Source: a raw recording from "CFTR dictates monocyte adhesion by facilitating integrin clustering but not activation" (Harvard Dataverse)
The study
The authors ask how CFTR, the channel mutated in cystic fibrosis, affects monocyte adhesion and the integrins involved. Flow-chamber recordings were made on three days, with or without the chemokine CCL2 and with 0, 10 or 50 µM CFTR inhibitor.

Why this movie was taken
It is one of several short 'Adherence' fields collected to compare these conditions; the file name is the assay, not a description of each cell. Here: no CCL2 (inferred from the folder label), 10 µM CFTR inhibitor (compound and timing not recorded), 15 September 2022. The monocyte source is not recorded for this assay. The paper describes a chamber coated with P-selectin and ICAM-1. Single panel, transmitted light with DIC-like relief; nothing is fluorescent and integrins are not labelled. Dark bands at top and bottom appear to be channel walls. Flow runs right to left (inferred). Shear stress and time since perfusion began are unknown. 30 raw frames, 0.1 s apart (inferred), 0 to 2.9 s; about 0.97 µm per pixel (inferred), 512 x 512 px. Fixed contrast, no registration. Cell density differs between fields.

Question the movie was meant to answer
How do monocytes behave on this coated surface under flow with CFTR inhibited and no CCL2?

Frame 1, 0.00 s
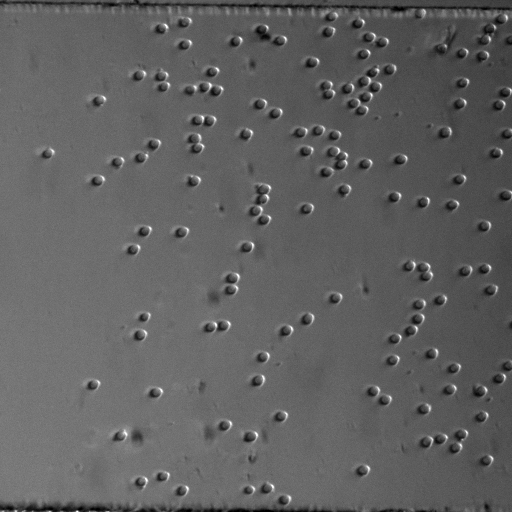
Monocytes are being perfused over a surface that mimics inflamed vessel wall. P-selectin on the coating binds PSGL-1 on the cells through bonds that form and break within fractions of a second, so a captured cell can roll while shear pulls it forward. ICAM-1 can hold a cell still only if enough of its β2 integrins, chiefly LFA-1, engage firmly, which takes both a high-affinity shape and gathering into clusters. In vessels a chemokine such as CCL2 normally triggers this through CCR2. Here CCL2 is absent, although PSGL-1 signalling alone can activate nearby β2 integrins within a second, as shown in neutrophils (PMC9692129). CFTR carries chloride and bicarbonate. Its loss weakens monocyte adhesion, ascribed to poor integrin activation in some work (PMC8699441) and to failed clustering with normal activation in other work (PMC13685610). With the channel inhibited, the test is whether cells roll, stop or let go.

Well over a hundred cells lie near the surface, almost all sharply focused and about 12 µm across. They are round, with no obvious spreading or lamellipodia, so they have not progressed to crawling. They are denser on the inferred upstream side, and many sit in pairs or short strings, perhaps because captured cells help catch others or slow them locally. A single frame cannot separate rolling from firm arrest, or either from cells drifting just above the coating; displacement over the next frames must decide.

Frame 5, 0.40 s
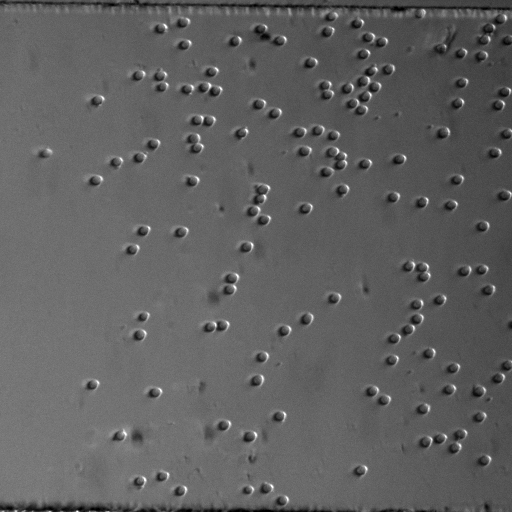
Most monocytes are now creeping downstream while staying next to the surface, which favours slow rolling over firm arrest. A typical cell advances about 0.7-1.5 µm in 0.4 s, roughly 2-4 µm/s, while marks on the chamber stay put, so stage drift does not explain it. Cells drifting freely at this height would normally go much faster, so adhesive bonds are probably braking them, with PSGL-1 releasing P-selectin at the rear as new bonds form in front.

The braking is uneven. A few cells barely move, perhaps paused or held by some active LFA-1. One isolated cell in the upper middle slips forward about 4-5 µm, mostly in the first 0.2 s, then slows, as expected if load-bearing bonds fail and others catch it. Cells in strings also creep, so contact with neighbours has not locked them in place. Weak LFA-1 engagement, whether from poor activation or poor clustering, would fit this, but without CCL2 or a matched control it cannot be credited to CFTR inhibition.

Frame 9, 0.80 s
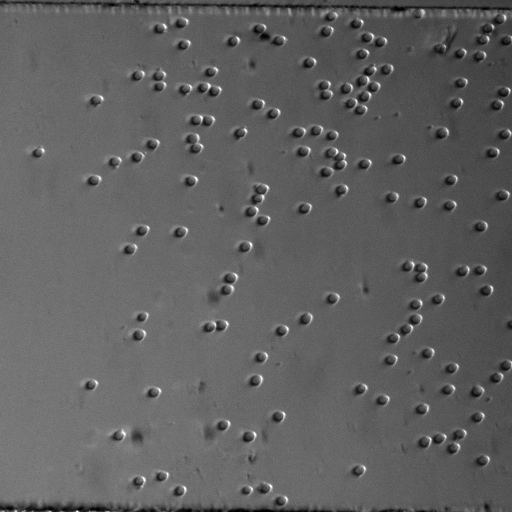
Most monocytes keep rolling slowly, advancing about 1 µm in 0.4 s, but a few now break this creep with sudden slips. The clearest is a lower-right cell beside a neighbour: it hardly moves until 0.6 s, is motion-smeared at 0.7 s, and by 0.8 s sits about 11 µm downstream, nearly a cell diameter, in sharp focus. Its neighbour only creeps, so a general surge in flow is unlikely. An isolated cell farther upstream slips about 6 µm, mostly between 0.4 and 0.5 s. The leading downstream cell slips about 7 µm, also mostly in that first tenth of a second, and then slows.

Each slip probably starts when the few bonds bearing the load fail together and ends when PSGL-1 catches fresh P-selectin. A stretched membrane tether giving way could look the same. These cells evidently lacked LFA-1-ICAM-1 bonds strong enough to hold them, yet they stay at the surface, so selectin capture probably still works.

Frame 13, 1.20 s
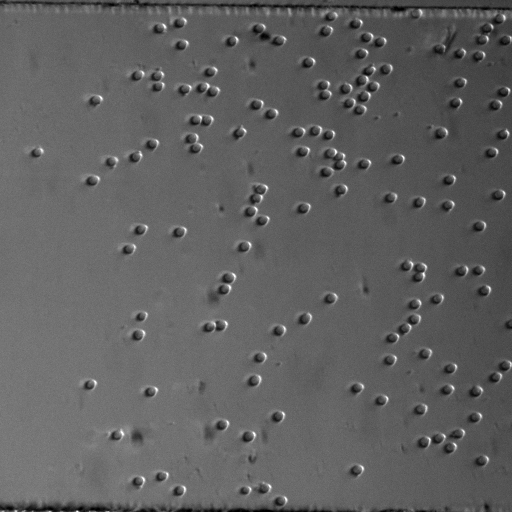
One monocyte has now let go, the first clear loss of a cell from the coating. This isolated cell, in the upper-left part of the group, creeps slowly until 0.9 s, then speeds up, covering about 1 µm by 1.0 s and another 2 µm by 1.1 s, when it looks faded, probably because it left partway through the exposure. By 1.2 s it is gone, with no matching cell farther along. Its last PSGL-1-P-selectin bonds probably failed one after another without replacements forming in time, so flow carried it away too fast, or too far out of focus, to follow. No LFA-1-ICAM-1 bond held it strongly enough. Its neighbours stay in place, arguing against a flow surge.

Almost all other cells remain and keep creeping, typically about 1 µm. Two, one at the upstream edge and the lower-right cell that had just slipped, advance 3-4 µm without leaving, while a few barely move. Selectin-like braking thus still retains most cells, but release is possible. One loss cannot show whether CFTR inhibition makes it likelier.

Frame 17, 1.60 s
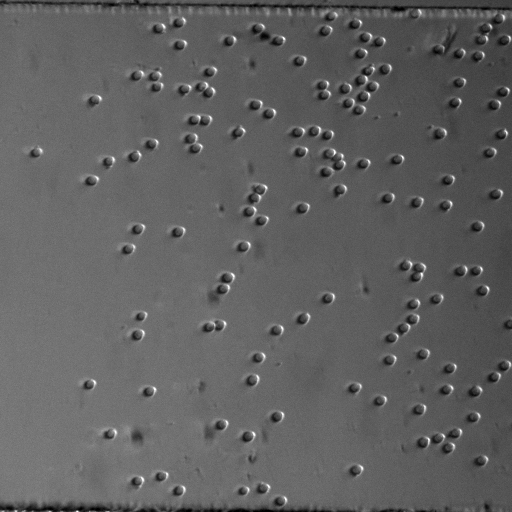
The monocytes continue rolling in stop-and-go steps, and this time every slip ends in recapture. The clearest comes from an isolated cell in the upper middle. It barely moves until 1.3 s, jumps 6-7 µm by 1.4 s and adds only about 1 µm by 1.5 s, then almost stops through 1.6 s. At the downstream lower edge of the group, another cell accelerates more gradually, slipping about 6-7 µm in all, half of it between 1.4 and 1.5 s. Staggered timing and quiet neighbours again point to local bond failure rather than a flow surge.

The rapid braking suggests that fresh PSGL-1-P-selectin bonds formed within a tenth or two of a second. The pause afterward could reflect a new cluster of bonds or brief help from LFA-1; it is too short to count as arrest.

Most other cells creep about 1 µm, and a few hardly move. I see no further release and no new capture, so the earlier loss looks uncommon over this short time. CFTR's contribution remains untestable without the matched control.

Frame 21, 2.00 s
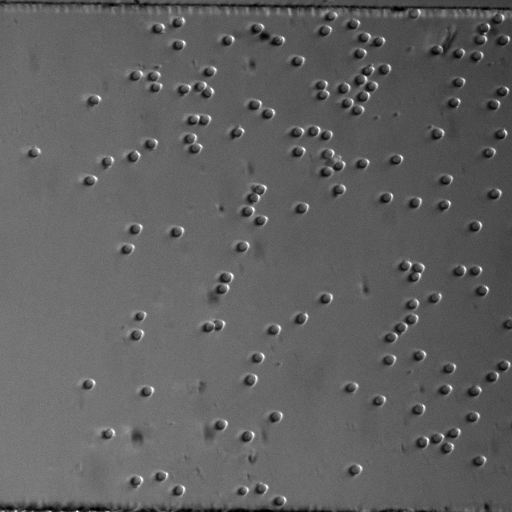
A monocyte packed among neighbours in the upper-middle cluster breaks from its hold and is caught in mid-slip. It stays in place until about 1.8 s and begins to shift by 1.9 s. At 2.0 s it appears twice in one exposure: a pale remnant where it sat, and a faint rounded body several micrometres downstream in the gap between other cells. It therefore jumped within about a tenth of a second. Its adjoining cells barely shift, so the failure was local. Its load-bearing PSGL-1-P-selectin bonds probably failed together, perhaps helped by crowding that limited its contact with the coating. Neighbour contact did not secure it, and any LFA-1-ICAM-1 bonds were too weak. Whether it will be held at its new place is not yet clear.

Elsewhere monocytes keep creeping about 1 µm, still rounded. The fastest, on the lower upstream side, covers roughly 4 µm in small steps rather than one jump, consistent with quicker bond turnover under continuous braking. I see no new capture and no clear new release, so retention still dominates, but that does not reveal CFTR's contribution.

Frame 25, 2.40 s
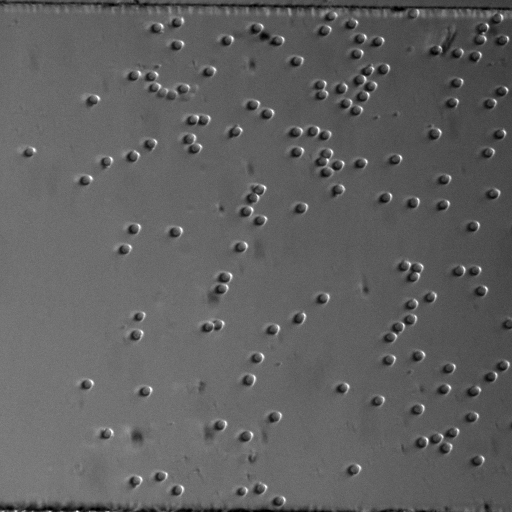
The monocyte slipping through the upper-middle cluster has been stopped again. It is a rounded body by 2.1 s, about 10 µm from where it began, wedged between neighbours, and moves only another 4-5 µm by 2.4 s. New PSGL-1-P-selectin bonds probably held it, perhaps with the adjoining cells blocking its path. One of them, which had not moved downstream at all, is nudged about half a micrometre sideways yet stays attached, so it is held much more firmly than its neighbours.

A larger slip is now under way upstream of the upper-left group. In a trio of monocytes, one cell begins to fade at 2.3 s; by 2.4 s two are missing and two faded cells lie roughly 35 µm downstream (27-44 µm, depending on which is which), beyond the third, which barely moves. At least one covered this within 0.1 s, over 250 µm/s, about a hundred times the usual creep, which shows how strongly bonds brake the others. They probably broke loose almost together, one perhaps dislodging the other. They now nearly touch cells ahead, but whether they have been recaptured is unclear.

Elsewhere a lower-right cell rolls about 8 µm without a large jump, while most creep about 1 µm. Bond strength thus varies widely between cells, and LFA-1 evidently did not secure the movers.

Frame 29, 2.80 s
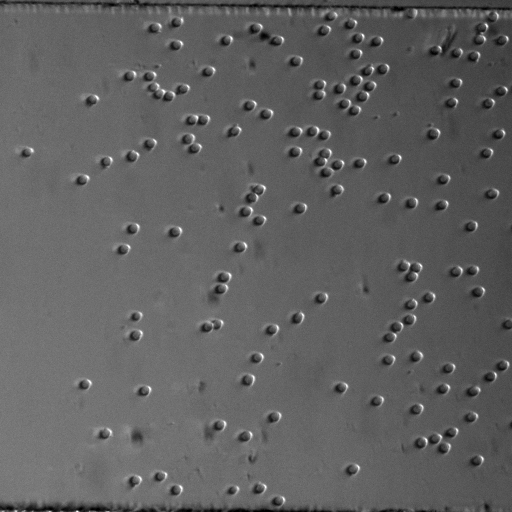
The two monocytes that broke loose from the trio have been recaptured, so even a slip of roughly 35 µm was not final. Both are sharp and rounded by 2.5 s and stay in a curved chain with cells ahead. They creep only another 3 µm or so over the whole interval, about 7-8 µm/s, still faster than the typical 2-3 µm/s. Fresh PSGL-1-P-selectin bonds probably caught them. Contact with those cells may have helped, through physical blocking or leukocyte L-selectin binding PSGL-1, but the cell just downstream was barely displaced.

Bond failure continues elsewhere: a smaller-looking monocyte near the lower wall moves only about 2 µm until 2.7 s, then slips 6-7 µm by 2.8 s. Most others creep about 1 µm, a few 3-5 µm. I see no new release, spreading or clear conversion to lasting arrest.

Over 2.8 s, this population mainly rolls slowly, with intermittent slips and usually recapture. That fits working selectin adhesion with limited LFA-1 engagement, but lacking CCL2 could produce the same pattern as inhibiting CFTR.

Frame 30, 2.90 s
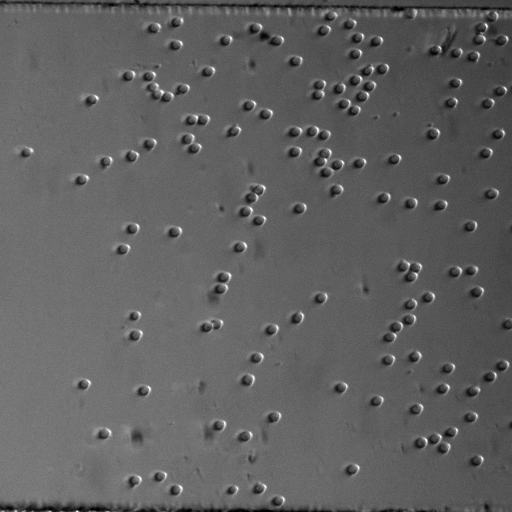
The monocytes keep rolling under selectin-like braking to the end of the recording, with no new release, capture or spreading. In this 0.1 s most cells move less than 1 µm. The small cell near the lower wall, which slipped about 7 µm in the previous step, now advances only about 1 µm, so fresh PSGL-1-P-selectin bonds have probably caught it.

In the curved chain, two touching cells, probably the recaptured pair, shift about 2 µm downstream and slightly sideways, while the cell just upstream stays put. Their bonds are evidently still turning over, so recapture has not become LFA-1-dependent arrest. The sideways component could mean they are being deflected around the cell ahead, though it is small.

With CFTR inhibited and no CCL2, these cells are therefore mostly retained but seldom firmly held. Without matched controls and longer recordings, weak LFA-1 engagement remains only an inference, and CFTR's contribution cannot be separated from missing chemokine.

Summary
Rolling adhesion keeps most monocytes on the coating throughout the movie, while flow keeps pulling them forward. Short-lived bonds, probably PSGL-1 on P-selectin, brake each round cell as rear bonds fail and front bonds form. Most cells cover about 5-12 µm in 2.9 s (roughly 2-4 µm/s; median 8 µm). Slips punctuate the creep: 11 µm in a lower-right cell by 0.8 s, 6-7 µm in an upper-middle cell by 1.4 s, and about 10 µm in a crowded upper-middle cell between 1.9 and 2.1 s, each followed by slowing or pausing. One cell is lost between 0.9 and 1.2 s. Two neighbours break loose by 2.4 s, travel roughly 35 µm, at least one of them at over 250 µm/s, and are held again by 2.5 s. Neighbours stay quiet during slips, so local bond failure explains them better than flow surges.

Only two of about 130 cells, one in the upper-middle cluster and one beside the upper wall, move less than 1 µm in 2.9 s, consistent with arrest. No cell spreads visibly.

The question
Partly answered. With CFTR inhibited and no CCL2, monocytes here mostly roll slowly, slip and catch again; two stay still and one clearly leaves. Preserved selectin binding with little strong LFA-1-ICAM-1 engagement would fit, but neither molecule is labelled, and poor integrin activation and poor clustering would look alike.

The movie cannot show that CFTR inhibition causes this. Two uninhibited fields of the same day without CCL2 also roll, at a similar pace (medians 8-9 µm in 2.9 s), with roughly 7-12% of cells stationary. A CCL2-treated field has about 17% stationary, and a field at 50 µM inhibitor about 2%. That order suits weaker arrest under inhibition. Yet another field at the same 10 µM dose has about a third of its cells stationary, so fields vary more than treatments do in this small sample. Many fields per condition at known shear and perfusion time, and longer recordings, are needed.

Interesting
1. Rolling differs greatly between cells: some stay put while one lower-right cell travels about 30 µm. PSGL-1 density, LFA-1 state, monocyte subset or patchy coating could explain this. The difference is clear; its cause is not. Track cells, then stain them for CD14, CD16, PSGL-1 and active β2 integrin; repeated stops at the same sites would implicate the coating.

2. Two slips end among other cells: the crowded upper-middle cell by 2.2 s and the loosened pair by 2.5 s. Neighbours may block moving cells, shelter them from flow or bind them through L-selectin. Confidence is low with so few events. Compare stopping distances at different densities, with and without L-selectin blockade.

3. A stationary cell in the upper-middle cluster holds while adjacent cells move, and even when a slipping neighbour arrives beside it and nudges it about half a micrometre sideways. This suggests arrest without added chemokine. I am confident of its immobility along the flow, unsure of LFA-1's role. Block LFA-1 or ICAM-1 and record for minutes; the cell beside the wall may simply experience lower shear.

